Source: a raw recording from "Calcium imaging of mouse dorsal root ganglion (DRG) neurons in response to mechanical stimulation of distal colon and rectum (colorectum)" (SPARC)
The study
The authors remove the mouse colorectum with its spinal nerves and T12 to S1 DRGs, keep them alive in warm Krebs solution, and image whole ganglia while the colorectum is stimulated mechanically, then chemically. The aim is to characterise the chemosensitivity of colorectal sensory neurons and where they lie.

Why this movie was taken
It is one of many routine recordings, not chosen for its content. S1 DRG, female, 19.7 weeks, zymosan group (not explained in the record). The stimulus, read from the file name, is probably graded distension (15 to 60 mmHg); onset times are not recorded. VGLUT2 neurons express GCaMP6f (brighter when calcium rises); only a small share of a ganglion's neurons serve the colon. Widefield. Top: fluorescence as deposited, reduced in size. Bottom: same field aligned, each spot's rise over baseline relative to its surroundings (black none, white 6%), lightly smoothed. The bottom panel hides field-wide changes; movement, focus shifts or debris can light it up, and rings or crescents during shifts are probably dust. 175 frames, about 35 s (timed from this mouse's other recordings), one in 12 kept, so brief events can be missed. Scale unknown.

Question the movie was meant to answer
Do any neurons in this ganglion change their calcium signal during the recording, and if so which, when and for how long?

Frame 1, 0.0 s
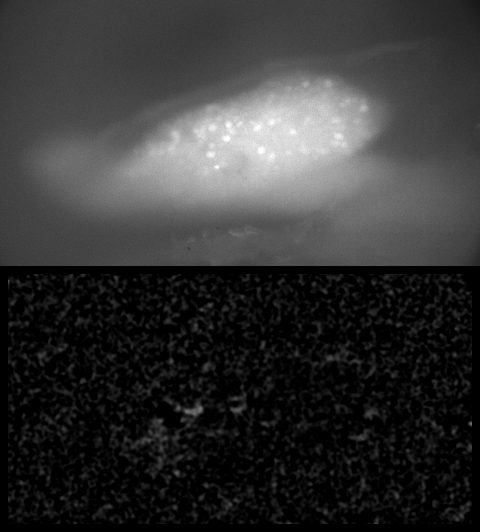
This S1 dorsal root ganglion houses the cell bodies of sensory neurons, each with one axon branch running out to a peripheral target and the other into the sacral spinal cord. A minority supply the colorectum through the pelvic nerve. In these afferents, stretch of the gut wall opens mechanically gated channels at the endings, and spikes travel to the ganglion and invade the soma. There voltage-gated calcium channels admit calcium, which GCaMP6f reports as a rise within a fraction of a second and a decay over roughly a second. Probable graded distension should therefore recruit a few scattered neurons, low-threshold ones early and high-threshold ones at noxious pressure; zymosan, if it was given to inflame the gut, might lower those thresholds.

At the start the ganglion looks quiet. Some two to three dozen somata stand out against a diffuse glow from deeper, out-of-focus neurons and fibres, but that resting brightness mixes indicator level, depth and basal calcium, so it does not mark active cells. In the relative-change map no compact, soma-shaped rise appears. The faint crescents beside a dark patch over the middle of the ganglion fit slight tissue displacement or dust better than firing.

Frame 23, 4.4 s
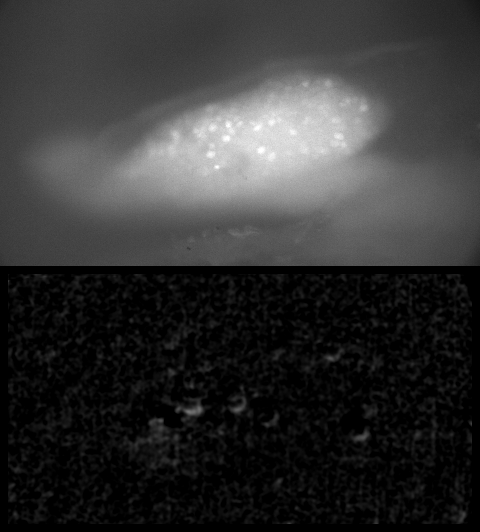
One neuron near the tapering end may already be loading calcium, while the rest of the ganglion stays quiet over these 4.4 s. Its soma is barely distinct and sits under the map's dark patch, but its brightness above its surroundings creeps up by about a third, without any jump. A burst of spikes should fill the whole cell body within a fraction of a second and clear over one to two seconds (PMC6513768). A slow creep instead suggests sparse firing that gradually sums, or a slow leak of calcium into the cell. No other soma changes.

The thin crescents in the map hold steady and share one orientation. They belong to rings about twice as wide as a soma that do not coincide with cell bodies, so they are most likely dust on the optics and not neurons. The ganglion itself does not move. Either the gut has not yet been distended, or the pressure recruits no visible afferent here. Single spikes, very brief transients and deeper neurons could still go undetected.

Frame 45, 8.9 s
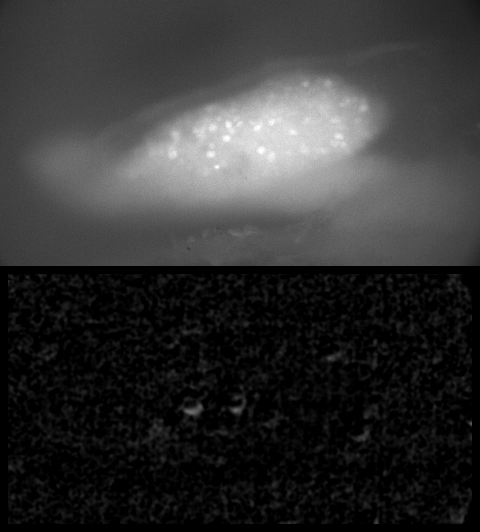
One neuron near the tapering end is building up calcium smoothly and ever faster. Its brightness above its surroundings roughly doubles between 4.4 and 8.9 s, so a barely distinct soma becomes a clear, compact cell body while its neighbours stay level. In the relative-change map its site is a dark patch that shrinks, most clearly over the last second or so, because the soma begins below its baseline and climbs toward it. The fading haze beside it is probably a by-product of subtracting the surroundings.

The ganglion does not move during this rise and the other somata stay as sharp and bright as before, so neither displacement nor refocusing explains it. The rise is a ramp without separate steps. Repeated spikes can sum into a ramp once they arrive faster than calcium is cleared. Entry through a leaky or depolarised membrane, outpacing pumps and mitochondria, would look the same. The unmoved tissue gives no sign that the gut has been distended yet.

A very faint spot below the main soma cluster begins to swell from about 8 s, perhaps a deep neuron. No other cell convincingly responds.

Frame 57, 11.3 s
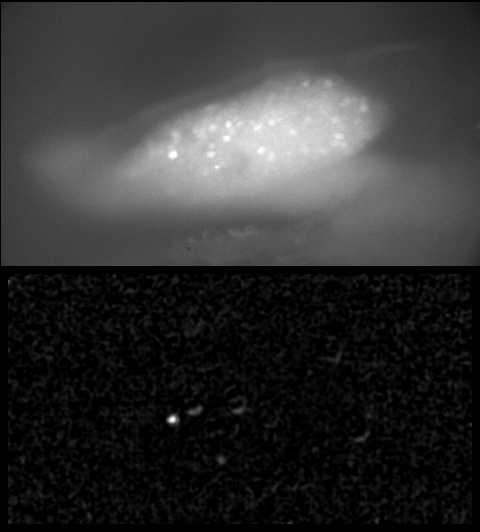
The neuron near the tapering end completes a steep calcium rise. Its brightness above its surroundings almost doubles again between 8.9 and 11.3 s, and the centre of the soma reaches the ceiling of the recording in the last half second or so, so its true peak is hidden. In the map the soma passes its baseline at about 10.5 s, becomes a faint disc at 10.9 s and a compact, intense spot at 11.3 s.

The climb has been continuous for at least seven seconds, speeding up throughout, which fits calcium entry that increasingly outruns clearance. The ganglion first moves only at about 11.1 to 11.3 s, by roughly a third of a soma width. If that jerk is the gut being distended and pulling on its nerve, which is a guess so far, this neuron was already most of the way up before the stimulus. Spontaneous repetitive firing or a failing cell would therefore explain it better than a stretch-sensitive ending.

A second, much fainter spot below the main soma cluster swells to a small peak near 10 s and then slips back a little. It could be a deeper neuron, but no distinct soma is visible there, so it remains tentative.

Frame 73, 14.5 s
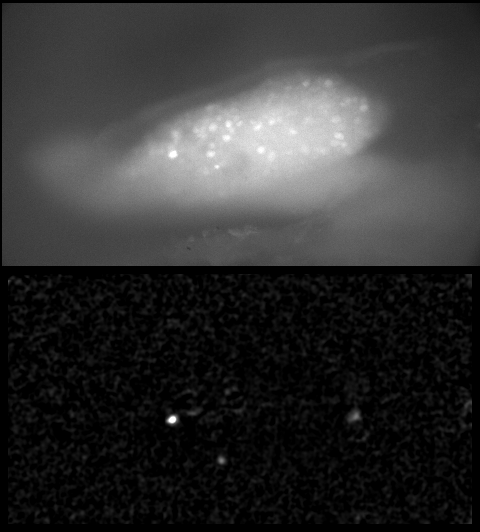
A second neuron, deep or out of focus at the lower margin of the blunt end, now raises its calcium. Its rise begins as the ganglion is displaced at about 11.2 s, takes most of a second, and strengthens slightly while the displacement is held to 14.5 s. The dust crescents step with the tissue in a fraction of that time, so a slower rise suggests calcium accumulating in a cell. If the displacement is the gut being distended, this is what a low-threshold stretch-sensitive afferent that fires through the hold would do. Its blurred outline and lack of a sharp soma mean movement cannot yet be dismissed.

The neuron near the tapering end stops climbing by about 11.7 s and then holds. Both the map and the raw fluorescence are clipped at its centre, but its dimmer, unclipped rim is level too, so the plateau is real. GCaMP6f would fall over one to two seconds if entry stopped, so calcium is still entering, through continued spikes or a leaky membrane.

The faint spot below the cluster nearly vanishes by 12.9 s, then returns stronger by 14.5 s. That could be intermittent firing in a deep neuron, but drifting debris is not excluded.

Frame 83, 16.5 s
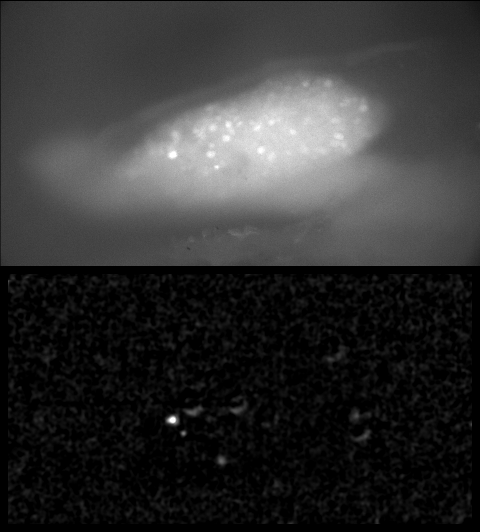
The blunt-end neuron begins to lose its calcium signal as the ganglion springs back toward its starting position at about 16.1 s. It had stayed high for almost the whole of the displacement, close to five seconds. Its fade unfolds over several frames, whereas the dust crescents strengthen in a single step. A gradual fade after a sudden return is what clearance by pumps would give once spiking stops. A hold of about five seconds also matches the distension steps used in an earlier study with this preparation (PMC6513768), so the displacement is probably the gut being filled and released.

The neuron near the tapering end behaves differently. It has kept its calcium high for about five seconds and does not fall when the tissue springs back, so held stretch is a poor explanation for it.

A tiny spot appears just beside this neuron, from about 15 s, clear by 15.9 s and then nearly steady. It is smaller than the neighbouring somata, so it could be a small or partly buried neuron, a short stretch of axon, or a speck. It begins several seconds into the displacement. The faint spot below the cluster hardly changes.

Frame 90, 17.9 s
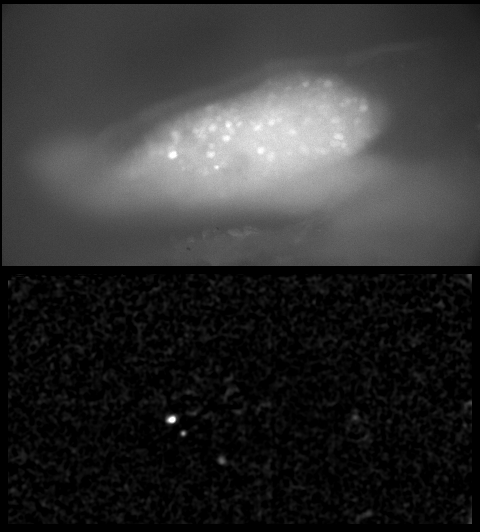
The blunt-end neuron goes on clearing calcium after the tissue has stopped moving. Between 16.1 and 17.5 s the ganglion sits still near its starting position, yet this signal falls by more than half over about a second, close to the one to two seconds GCaMP6f takes to recover in these somata (PMC6513768). The dust crescents do not decline during that pause. Movement alone therefore cannot explain it, and an afferent that fired through the displacement and then stopped can. From 17.7 s the ganglion is pulled away again, further than before, and the signal has just begun to return by 17.9 s.

The neuron near the tapering end stays at high calcium, now for more than six seconds, through release and renewed pull alike. Its calcium does not follow the movement. The crescents thin out around 17.7 to 17.9 s because the dust passes through its average position relative to the tissue.

The tiny spot beside it persists, slightly brighter, and the faint spot below the cluster holds. Both keep their place among the somata during the shift, which argues against dust fixed in the optics. Small or deep neuronal parts are possible, as is debris on the tissue.

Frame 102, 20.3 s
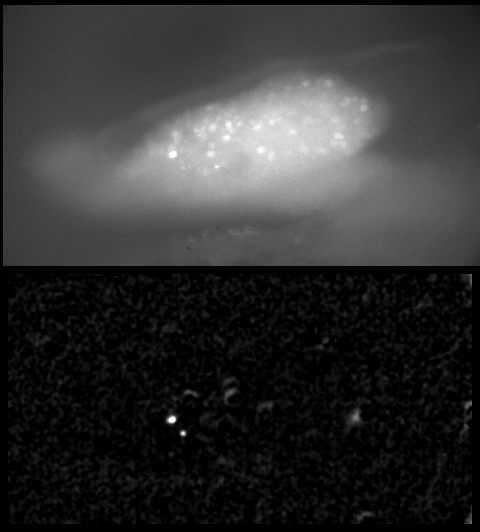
The blunt-end neuron fires up again as the ganglion is held in its second, larger displacement. Its signal recovers within about a second of the pull and is back to its earlier height by about 19 s, where it stays. The displacement is about twice the earlier one but the response is no bigger, so the signal does not simply scale with movement. A low-threshold afferent already driven close to its limit by the first step would look like this, although pressure itself is not recorded.

The neuron near the tapering end has held high calcium for about nine seconds, unmoved by this second pull.

The tiny spot beside it climbs gradually until about 19.5 s, then stays high. It now coincides with a small bright point in the raw fluorescence, so a small or partly buried neuron is more plausible. A stretch of the first neuron's axon should have risen with its soma, not about four seconds later. A speck coming into focus is still possible.

The faint spot below the cluster fades almost completely by 20.3 s, while the displacement is still held. That could be calcium clearance in a deep cell that fires independently of the stretch, or debris leaving focus.

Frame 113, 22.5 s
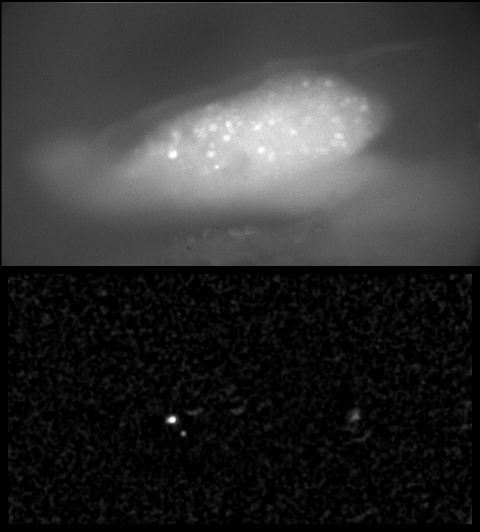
The blunt-end neuron holds its calcium through the second displacement and starts to lose it as the ganglion springs back at about 22.4 s. High for roughly four seconds under a maintained pull, it behaves like a slowly adapting stretch-sensitive afferent, now for a second time.

The smaller neighbour of the main neuron stays high until about 21.7 s and then declines, slightly before the tissue springs back, and drops further by 22.5 s, when its point in the raw fluorescence is almost lost. Because the decline starts before the movement, loss of focus during the shift does not account for all of it, and a small neuron that has stopped spiking remains plausible. A drift out of focus is not excluded.

The neuron near the tapering end still holds high calcium, now for about eleven seconds and through another release. Its calcium entry evidently does not depend on the pull, so tonic spontaneous firing or a leaky, overloaded cell is more likely than held stretch. The crescents flip sides with the shift, as dust should when the tissue slides beneath it.

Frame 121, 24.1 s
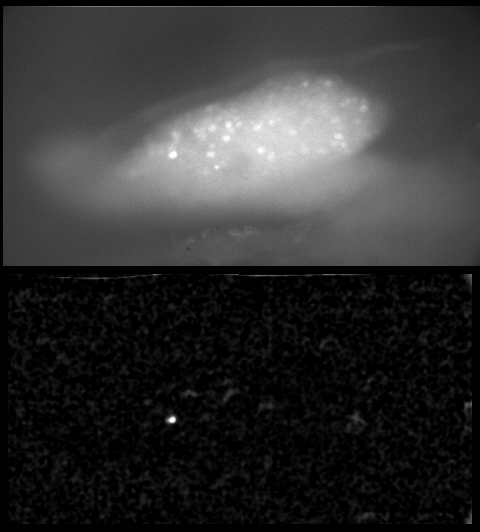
The blunt-end neuron clears its calcium for a second time while the ganglion lies still after springing back. From 22.5 to 23.9 s its signal declines steadily, whereas the dust crescents keep nearly the same form, so the fall is physiological and not a by-product of position. At 24.1 s the ganglion is pulled away for a third time and the signal begins to reappear. On at release off, twice over, is strong evidence that this cell follows the probable distension.

The smaller neighbour of the main neuron returns to baseline. It dims progressively, is barely detectable by 23.3 to 23.5 s and is gone by 24.1 s, and it does not return with the third pull. A small or deep neuron that stopped spiking and cleared its calcium over about a second is plausible, but its timing follows the displacements only loosely. Slow defocus or departing debris is not excluded.

The main neuron near the tapering end still holds high calcium, now for almost thirteen seconds. No other neuron responds.

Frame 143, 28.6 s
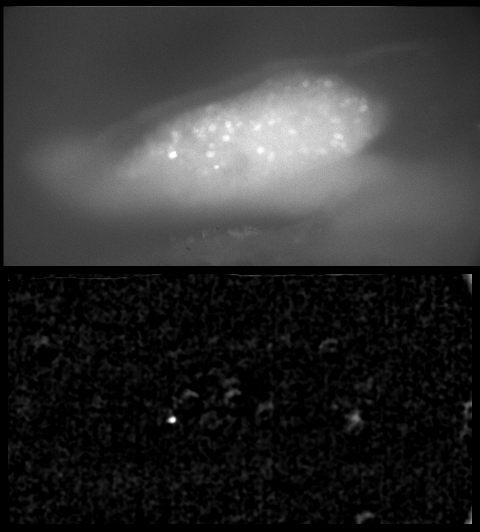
The blunt-end neuron responds to the third displacement, but more slowly. Its signal climbs over two to three seconds after the pull at 24.1 s and reaches its former height by about 26.5 to 28.5 s, while the ganglion stays put and the crescents are nearly level. Calcium building up in a deep cell explains a climb during a steady hold, and displacement does not. The delay might mean that the ending fires less at first, through fatigue or adaptation after two steps, but slight defocus of a cell near the margin could also blunt the onset and give its star-like outline.

The neuron near the tapering end has now held high calcium for about seventeen seconds, with only a slight fall along its dimmer rim. Having ignored each pull and release so far, it is more likely to be firing spontaneously, or to be a stressed or injured cell with a leaky membrane or failing calcium extrusion, than to be an afferent under held stretch.

The smaller neighbour stays near baseline apart from a weak flicker lasting under a second at about 27.5 s, too faint to count as a second activation.

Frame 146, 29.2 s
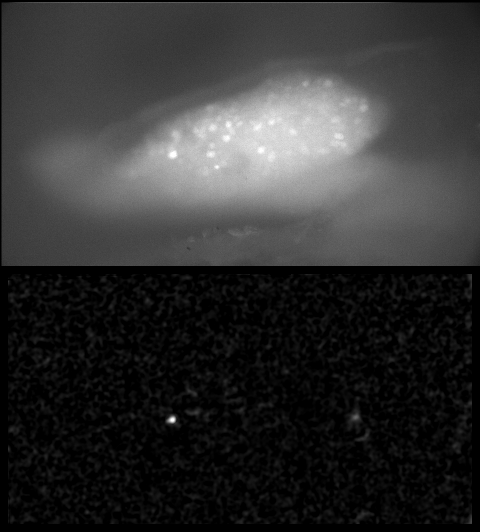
The blunt-end neuron starts to lose its calcium signal for the third time as the ganglion springs back at 29.0 to 29.2 s. The pull had lasted close to five seconds, about as long as the first one. The core of the signal outlasts the dust crescents, which thin and almost vanish in the same step, as expected if calcium takes longer to clear than the tissue takes to move. The thin arc that appears just below it at 29.2 s is the edge of a dust ring uncovered by the shift.

The neuron near the tapering end keeps its calcium high, now for almost eighteen seconds, and again does not fall on release. Calcium is still entering about as fast as it is cleared, through spontaneous spiking or through a leaky membrane. No new neuron is recruited.

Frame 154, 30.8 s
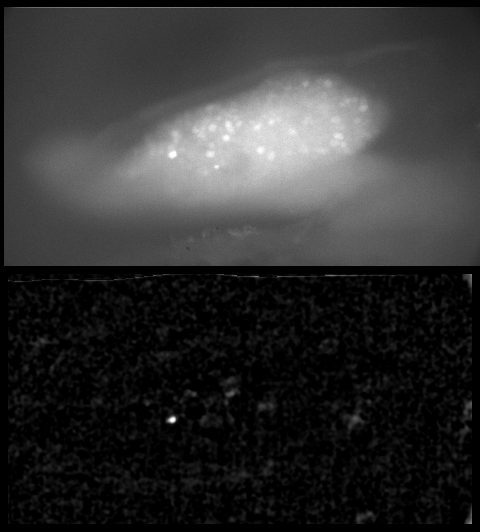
The blunt-end neuron clears its calcium a third time, then meets a fourth pull. With the ganglion still from 29.2 to 30.4 s, its signal sinks close to its between-pulls low by 30.0 to 30.6 s. At 30.6 to 30.8 s the ganglion is displaced again, by about one soma width in all, and the signal begins to return. Four displacements, the completed ones lasting about five seconds with gaps of about a second and a half, look like four graded steps of gut distension tugging on the attached nerve, as used before in this preparation (PMC6513768), although no pressure trace confirms it.

The neuron near the tapering end keeps its calcium high, now for more than nineteen seconds, through this pull as through the others.

Diffuse patches appear over several somata at 30.8 s, just as the field's edges jump and the cell bodies look slightly softer. Synchronous firing should fill discrete somata, so movement across the dust with some defocus is more likely. No further neuron is convincingly recruited.

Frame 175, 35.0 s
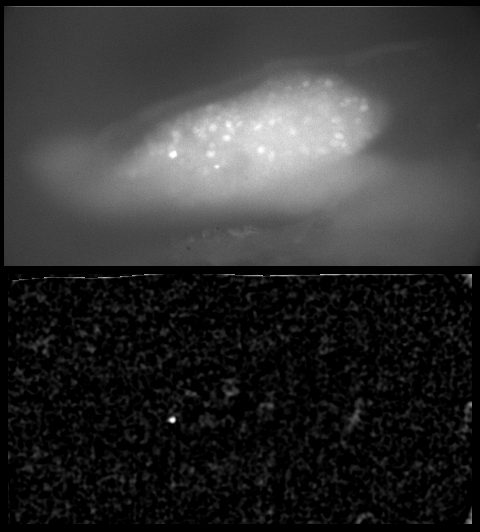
The blunt-end neuron responds to the fourth pull too. Its signal climbs to its usual height by about 32 s, then sags from about 33.5 s although the ganglion stays displaced to the end. Sagging under a maintained pull fits partial adaptation of the ending, though slight defocus may contribute and explain the thinning to an oblique streak. The recording ends before a final release, so its last recovery is not seen.

The neuron near the tapering end stays at high calcium to the end of the recording, about 24 seconds after it reached its plateau, so its duration is only a lower bound. Its dimmer rim has lost roughly a sixth of its brightness since 12 s, a slow decline that the clipped centre hides and that bleaching or focus could partly explain. It ignored all four pulls and three releases, so spontaneous firing or a leaky, overloaded cell is more likely than held stretch.

The diffuse patches of 30.8 s sharpen into arcs by 31.4 s and hold, as expected of dust. The grainier map at 35.0 s is noise across the field. This leaves one cell that follows the probable distension and one that changes without regard to it; the smaller neighbour remains tentative.

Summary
Sensory neurons in this S1 ganglion carry signals from peripheral targets, including the colorectum, to the sacral cord. Spikes invading a soma open calcium channels, and GCaMP6f reports the balance between calcium entry and clearance. The ganglion is displaced four times, from about 11.2, 17.7, 24 and 30.6 s, each completed hold lasting close to five seconds with gaps of about a second and a half. These are probably the distension steps tugging on the nerve: the same sequence occurs in the other distension recording of this ganglion and not in its two shear recordings, and earlier work used 5 s steps (PMC6513768). A deep or blurred neuron at the lower margin of the blunt end rises over about a second in the first two steps and more slowly later, and fades over a second or so after each release, while the tissue lies still. A neuron near the tapering end behaves differently. It ramps smoothly from the first seconds, has all but reached its plateau by 11.3 s, as the first step starts, and stays high to 35.0 s whatever the tissue does. A smaller neighbour brightens from about 15 s, peaks near 19.5 s and is gone by 24.1 s. The crescents are dust on the optics, not somata.

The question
Yes. The blunt-end neuron follows the probable distension: raised at about 11.5 to 16, 18 to 22.3, 24.5 to 29 and 31 to 35 s, and falling in each gap. The neuron near the tapering end changes most, from a slow creep before 4.4 s to a plateau from about 11.7 s that lasts at least 23 s, but not in step with the stimulus. The smaller neighbour is a probable third active cell, for about 9 s, and the faint spot below the cluster (about 8 to 20 s, with a dip near 12.9 s) a weaker fourth; neither follows the steps. The movie answers which cells and roughly when. Actual pressures, the main neuron's true peak (its centre is clipped), brief events and deeper cells remain unknown.

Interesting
1. The blunt-end neuron responds from the first, smallest displacement and does not grow with later ones. It fits a low-threshold muscular afferent, a class that responds to every pressure step (PMC6513768). I am fairly confident, because the same spot follows the steps in the second distension recording, keeps its place among the somata while the dust does not, and fades more slowly than the tissue moves. Confocal imaging with a pressure record would settle its class.

2. The largest calcium rise is not a distension response. The main neuron ramped before the first step, ignored every release, and is already bright throughout the other three recordings of this ganglion that I compared, which the file names suggest came later. Lasting calcium overload in a stressed or injured cell, or persistent spontaneous firing, are the likeliest causes. Lidocaine on the nerve has been used to silence spontaneous firing and reveal true baseline calcium (PMC11017743); a fall would indicate spikes arriving from the periphery, no change a leak or firing that starts in the soma.

3. The smaller body and the faint spot come and go without regard to the steps, and each brightens again at the same place in a shear recording from the same focal layer. That makes neurons more likely than drifting debris, with spontaneous activity the simplest explanation. I have moderate confidence for the smaller body and low confidence for the faint spot. Recording for minutes without a stimulus would test this.

